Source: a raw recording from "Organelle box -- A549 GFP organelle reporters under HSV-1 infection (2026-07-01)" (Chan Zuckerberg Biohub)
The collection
Live A549 human lung adenocarcinoma cells, each well carrying one GFP-tagged organelle marker (NPM1, H2BC21, SLC3A2, ACTB, G3BP1 or CLTA), uninfected or given mCherry-tagged herpes simplex virus 1 (HSV-1) at MOI 3, so that organelles can be compared with and without infection. For this marker there are 16 infected fields (well B6) and 9 uninfected fields (well A6).
This movie: one field of well B6, CLTA marker, HSV-1 at MOI 3. Top left: GFP-CLTA (clathrin-coated vesicles), maximum projection that may not span the cells' whole depth. Top right: label-free phase reconstructed from brightfield, one plane. Bottom left: the virus's mCherry, which fills infected cells, one plane. Bottom right: Hoechst (DNA), one plane. Spinning-disk confocal, 0.351 µm per pixel. Seven frames, at 0, 3, 6, 9, 12, 15 and 18 h after virus was added; cells can move, divide or detach unseen between frames. Fluorescence is shown at gamma 0.7 with fixed contrast; the brightest parts can saturate. No correction for bleaching, drift or focus. Fields of one well may overlap and are not independent replicates. The field was not chosen for what it shows.

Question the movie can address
Do the clathrin marker, cell shape, DNA stain and viral mCherry signal change over 18 h after virus is added, and if so when and in which cells?

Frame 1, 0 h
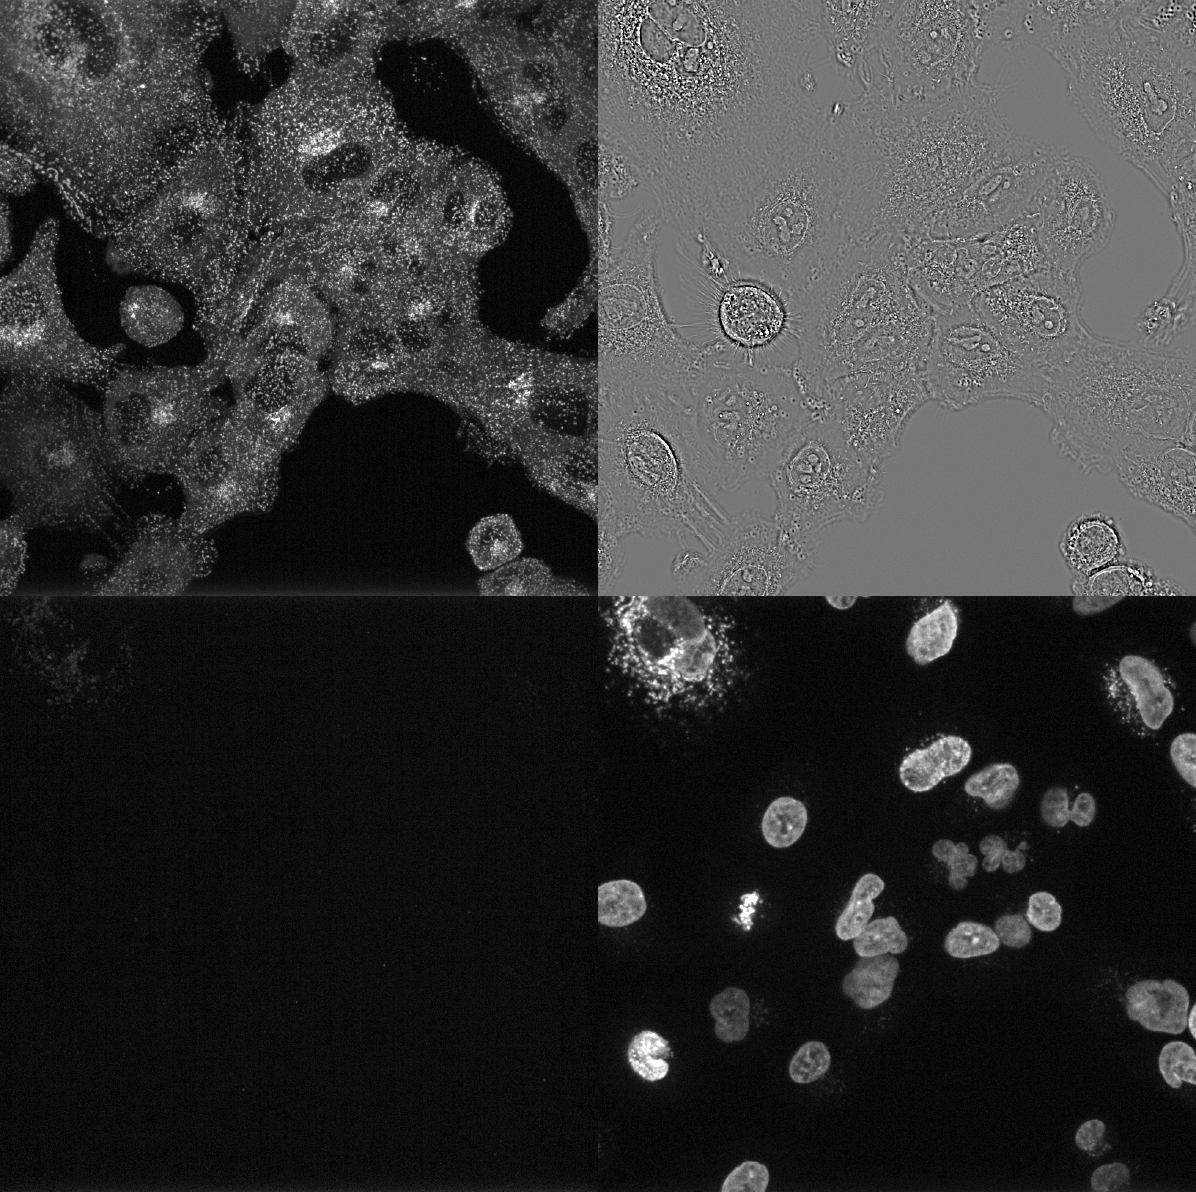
These A549 lung epithelial cells are running ordinary membrane traffic, and the virus has not yet visibly altered them. Clathrin light chain A is part of the coat that buds vesicles from the plasma membrane and from the trans-Golgi network and endosomes. GFP-CLTA fits both: scattered puncta spread out to the cell margins, probably coated pits and vesicles, and a denser cluster sits beside many nuclei, probably the Golgi and recycling endosomes.

In other work, HSV-1 enters by glycoprotein-driven fusion, its capsid travels to the nucleus, and its DNA is transcribed and replicated there. Viral mCherry should therefore report expression rather than entry, and the experiment asks whether clathrin, cell shape and DNA change as it rises. At 0 h no cell shows cell-filling mCherry. The faint specks in the giant multinucleate cell match its cytoplasmic Hoechst-channel granules, so they are probably autofluorescent or dye-loaded lysosomes.

Most cells are flat and spread in a patchy sheet. One is in mitosis, rounded on retraction fibres with condensed chromosomes and mostly dispersed clathrin. An isolated pair beyond the colony edge is also rounded but has interphase nuclei, so these two were poorly spread before infection could act. Several nuclei are lobed or fragmented, so irregular nuclei here predate any visible viral effect and cannot later be credited to infection by themselves.

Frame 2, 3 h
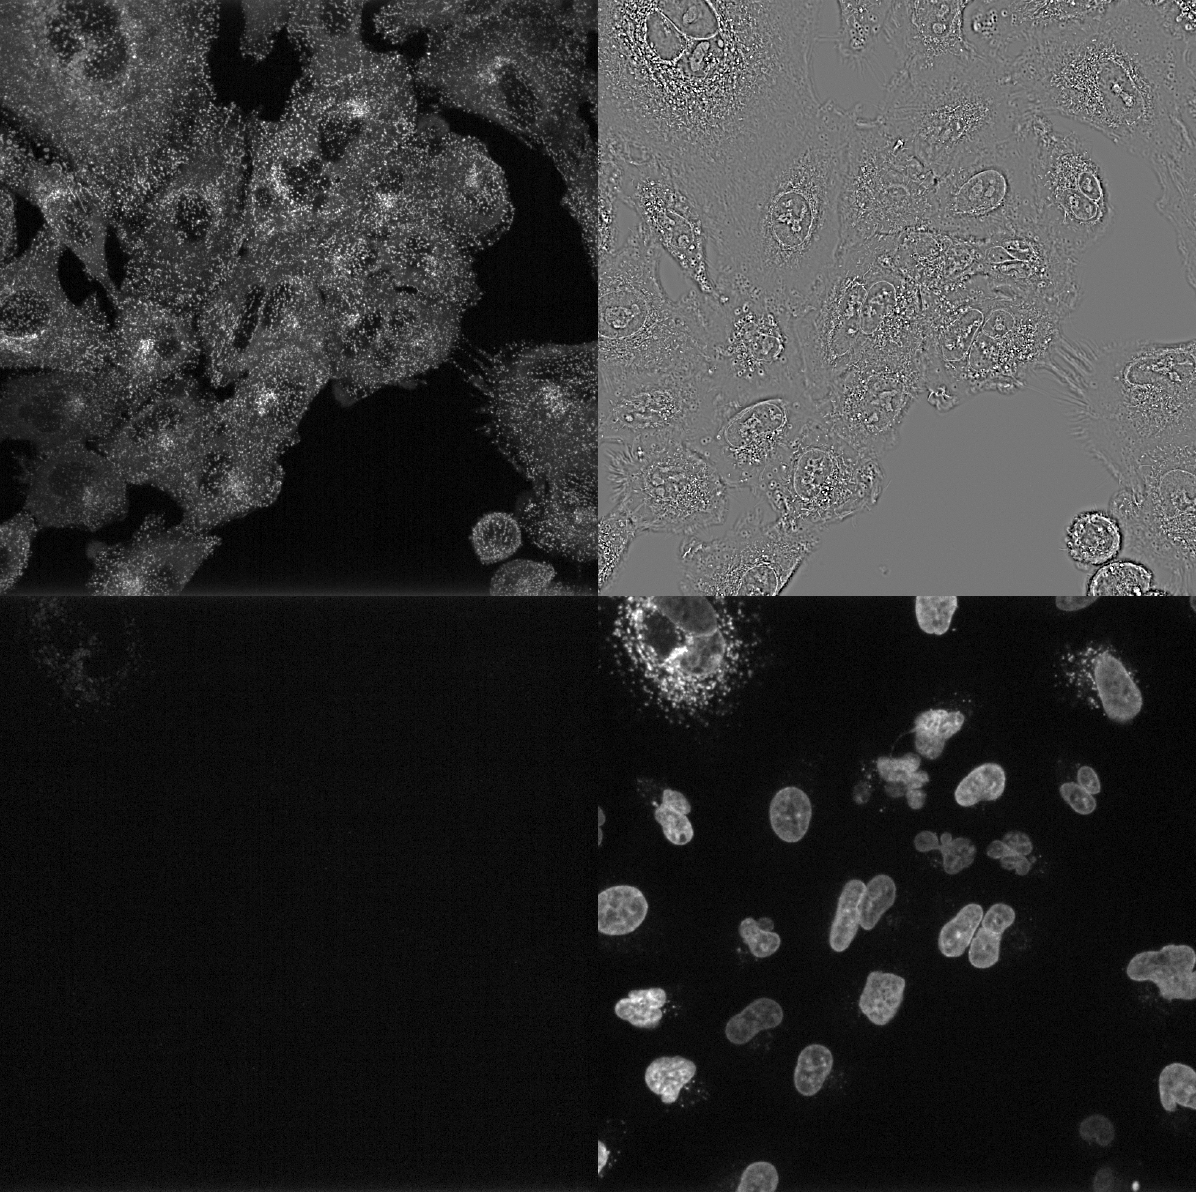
The cells are still growing, dividing and moving, and infection is not yet visible. No cell has filled with viral mCherry; the giant cell's faint specks persist, which fits autofluorescence or dye. In other work HSV-1 transcription begins within this window, so the cells may be infected before the reporter becomes detectable.

The rounded mitotic cell has gone, and two spread cells with small, lobed nuclei now lie nearby, probably its daughters. Two nuclei with bright, clumped chromatin at 0 h, probably entering mitosis, have each apparently given way to a pair. One pair is lobed, with a thin DNA thread running between them, probably a chromatin bridge from faulty segregation. That could also explain why irregular nuclei are common here without viral damage.

Clathrin keeps its scattered puncta and juxtanuclear clusters, so any early viral effect on trafficking is not evident. A cell at the colony's edge has pulled away, leaving clathrin-dotted retraction fibres, consistent with ordinary migration.

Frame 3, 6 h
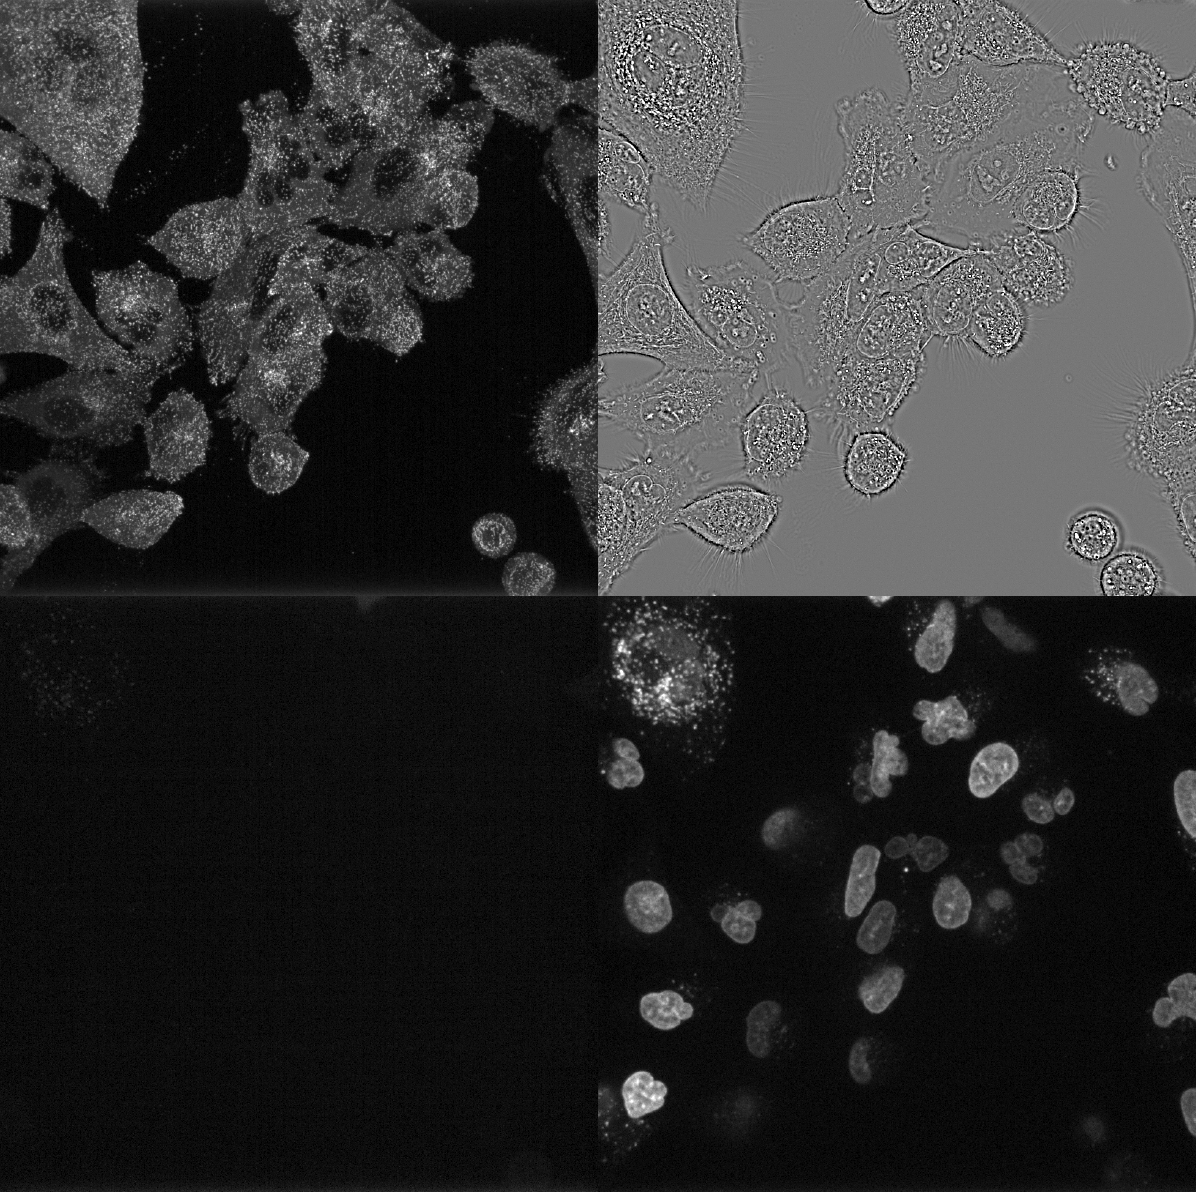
The cells are losing their grip on the substrate, the first strong change in the field, while nearly all still lack detectable viral mCherry. Between 3 and 6 h many flat cells shrank or rounded, cell cover fell from about 71% to 50% of the field, and retraction fibres now fringe their margins. The giant cell has also pulled back its edge, leaving clathrin specks behind, probably on membrane still stuck to the substrate. The rounded cells with visible nuclei lack condensed chromosomes, so mitosis does not explain this. Two other infected fields retract over the same interval, while three uninfected fields keep spreading, so an early viral effect is likely; one well of each cannot exclude a difference between wells. The first viral expression is faintly detectable in a cell at the upper field edge, one at the right edge and one of the isolated pair.

Clathrin puncta persist, but compact juxtanuclear clusters drop from about 15 to 8, while uninfected fields keep theirs. Golgi reorganisation could cause this; in other work viral ICP0 dismantles microtubule networks (PMC2882321), which could loosen such clusters. Thicker cells projecting more puncta together could also hide them. Nuclei mostly keep their earlier forms; some blurred, dim ones probably rose out of the imaged plane as their cells rounded.

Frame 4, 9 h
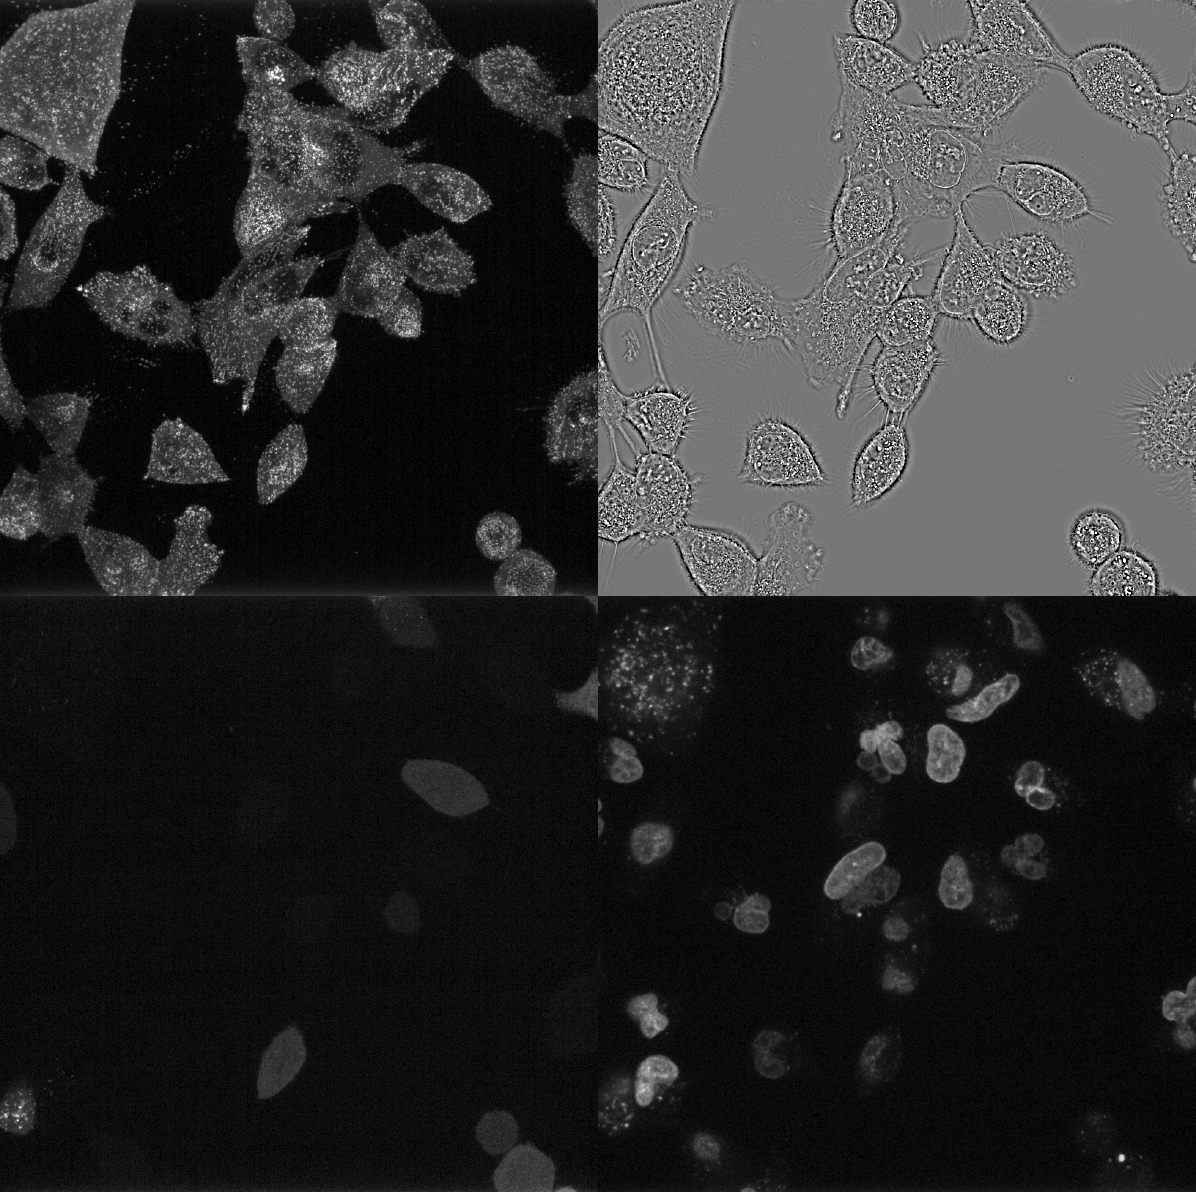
Viral gene expression has now become visible, but strongly only in a minority of cells. mCherry fills two spindle-shaped cells at the colony's edge, the isolated rounded pair and several cells at the field margins, about nine in all, and is only just detectable in a similar number, including the giant cell. The spindle cells were probably already rounded at 6 h, so their retraction preceded strong expression. The isolated pair was round from 0 h, so its shape says nothing about infection. The right-edge and upper-edge cells that were faint at 6 h have also turned clearly positive. Many shrunken neighbours remain without clear signal, so they may be infected below detection, or retraction may have another cause.

The sheet keeps breaking into separate cells joined by thin tethers, as cells lose contacts and pull in their margins. In mCherry-filled cells, clathrin puncta are scattered with little juxtanuclear cluster, while an mCherry-negative cell in the colony keeps a dense one; rounding could contribute. One spindle cell's nucleus has a bright Hoechst rim and another's is dim and mottled, possibly because viral replication compartments are displacing chromatin; in other cells chromatin is concentrated at the nuclear periphery by 8 h (PMC6832731). The lower-left cell has granular mCherry that overlaps Hoechst-channel granules, but it also has a clear diffuse signal, so it too is expressing.

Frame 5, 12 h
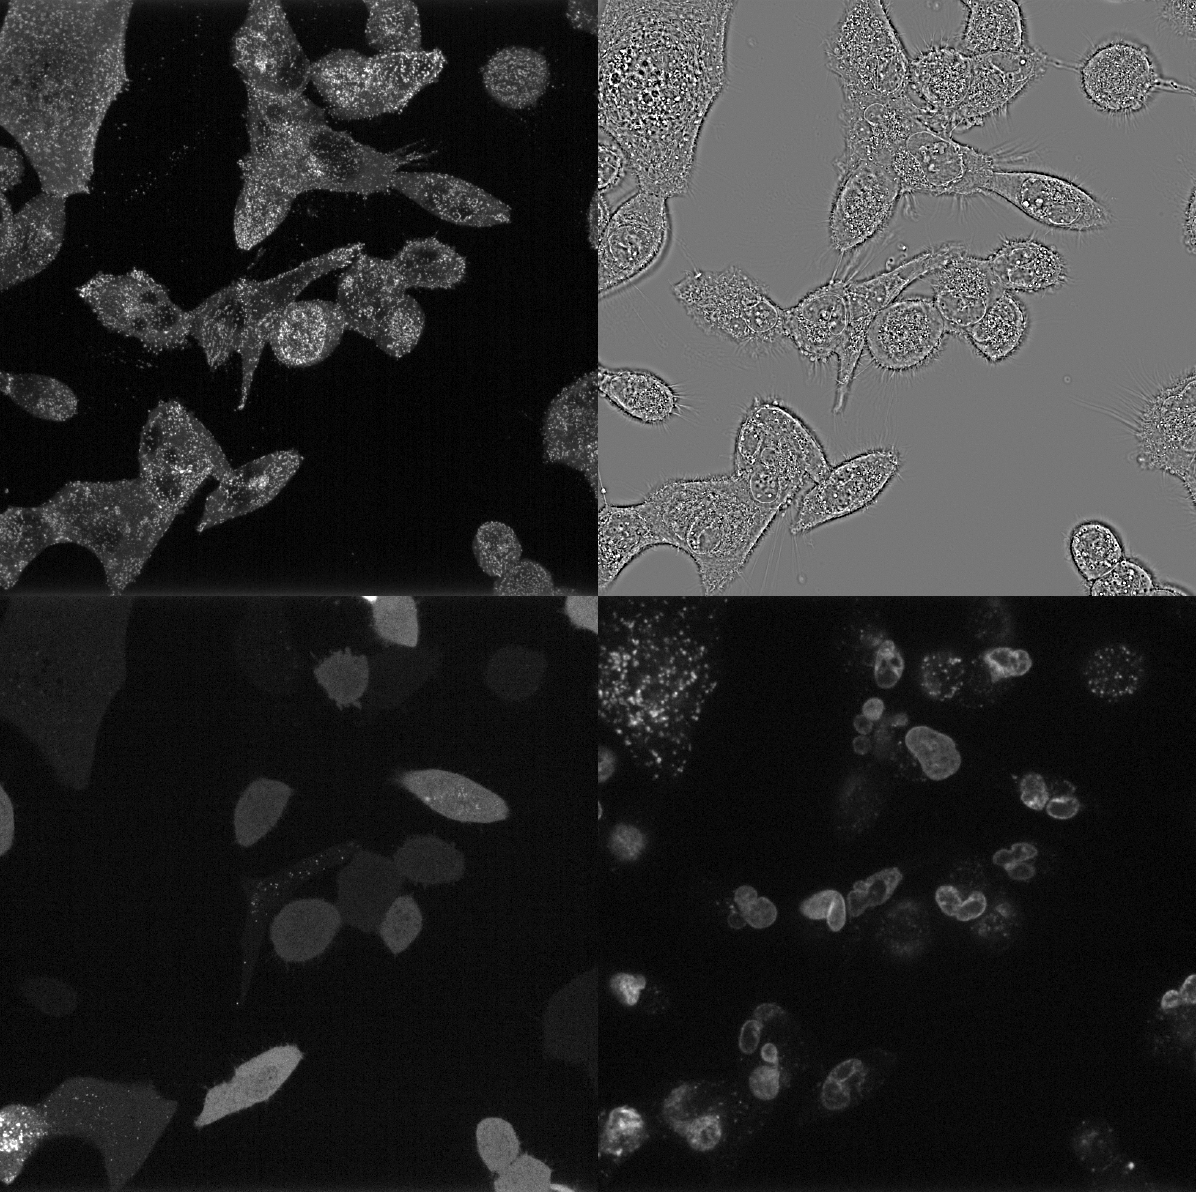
Viral gene expression has spread to most of the field but remains asynchronous. The cells already positive at 9 h have brightened, the two spindle cells roughly threefold, and several shrunken neighbours that were faint or negative now fill with mCherry, supporting infection below detection then. The giant cell's diffuse mCherry, barely detectable at 9 h, is now clear but still weak, perhaps because its large volume dilutes the reporter. The upper-right cell has rounded with only weak signal, while some flat cells remain negative, so shape and reporter level are not tightly coupled.

In the central cluster, two touching rounded cells have given way to one larger round, evenly mCherry-positive cell. They may have fused, or one may have moved away between frames.

Clathrin still forms abundant puncta, so coats persist despite strong viral expression. In that round cell they crowd over and around the nucleus, perhaps partly from projection through its height. The bright lower spindle cell, probably the one seen at 9 h, has a compact cluster, so cluster loss is not uniform in infected cells.

Its nucleus now has a Hoechst rim around dark interior regions, as expected if replication compartments marginalise chromatin. An apparently mCherry-negative neighbour has similar rims, so these alone do not identify infection.

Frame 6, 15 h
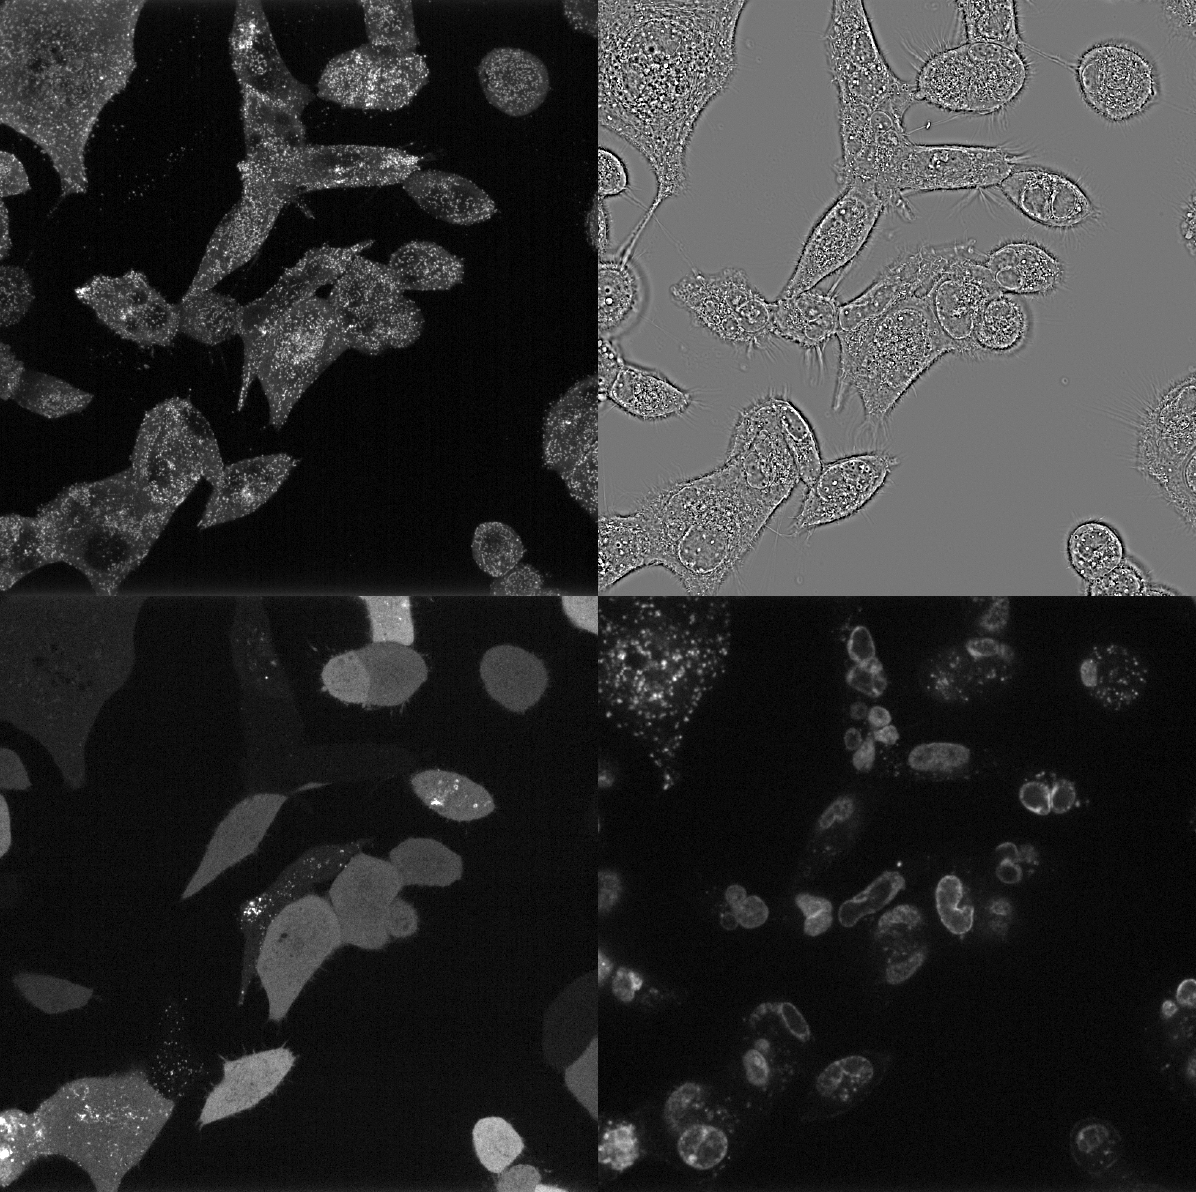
Viral gene expression is catching up in the late cells rather than rising everywhere. The isolated upper-right cell, only weakly positive at 12 h, now fills with mCherry, so its rounding preceded strong expression. The central cluster has also brightened, while the early lower spindle cell gained only about a quarter and the upper spindle cell barely changed, perhaps nearing a plateau. Two flat colony cells remain faint, and some neighbours show no clear diffuse signal.

A bright and a dimmer cell near the upper edge keep a sharp mCherry boundary within one smooth outline, so they adhere tightly without mixing cytoplasm. The round central cell has re-extended into a teardrop, so rounding is not one-way or yet lethal. Two nuclei now lie inside its evenly filled outline, which favours fusion of the two cells that touched there at 9 h, although a single binucleate cell could look the same.

More positive cells now have nuclei with Hoechst rims and cleared interiors, consistent with expanding replication compartments. mCherry granules have intensified in several cells, perhaps lysosomes collecting the reporter; beside the lower spindle cell one speckled cell has only a trace of diffuse signal, so uptake or autofluorescence remains possible for its specks.

Clathrin puncta persist throughout, and the lower spindle cell keeps its cluster.

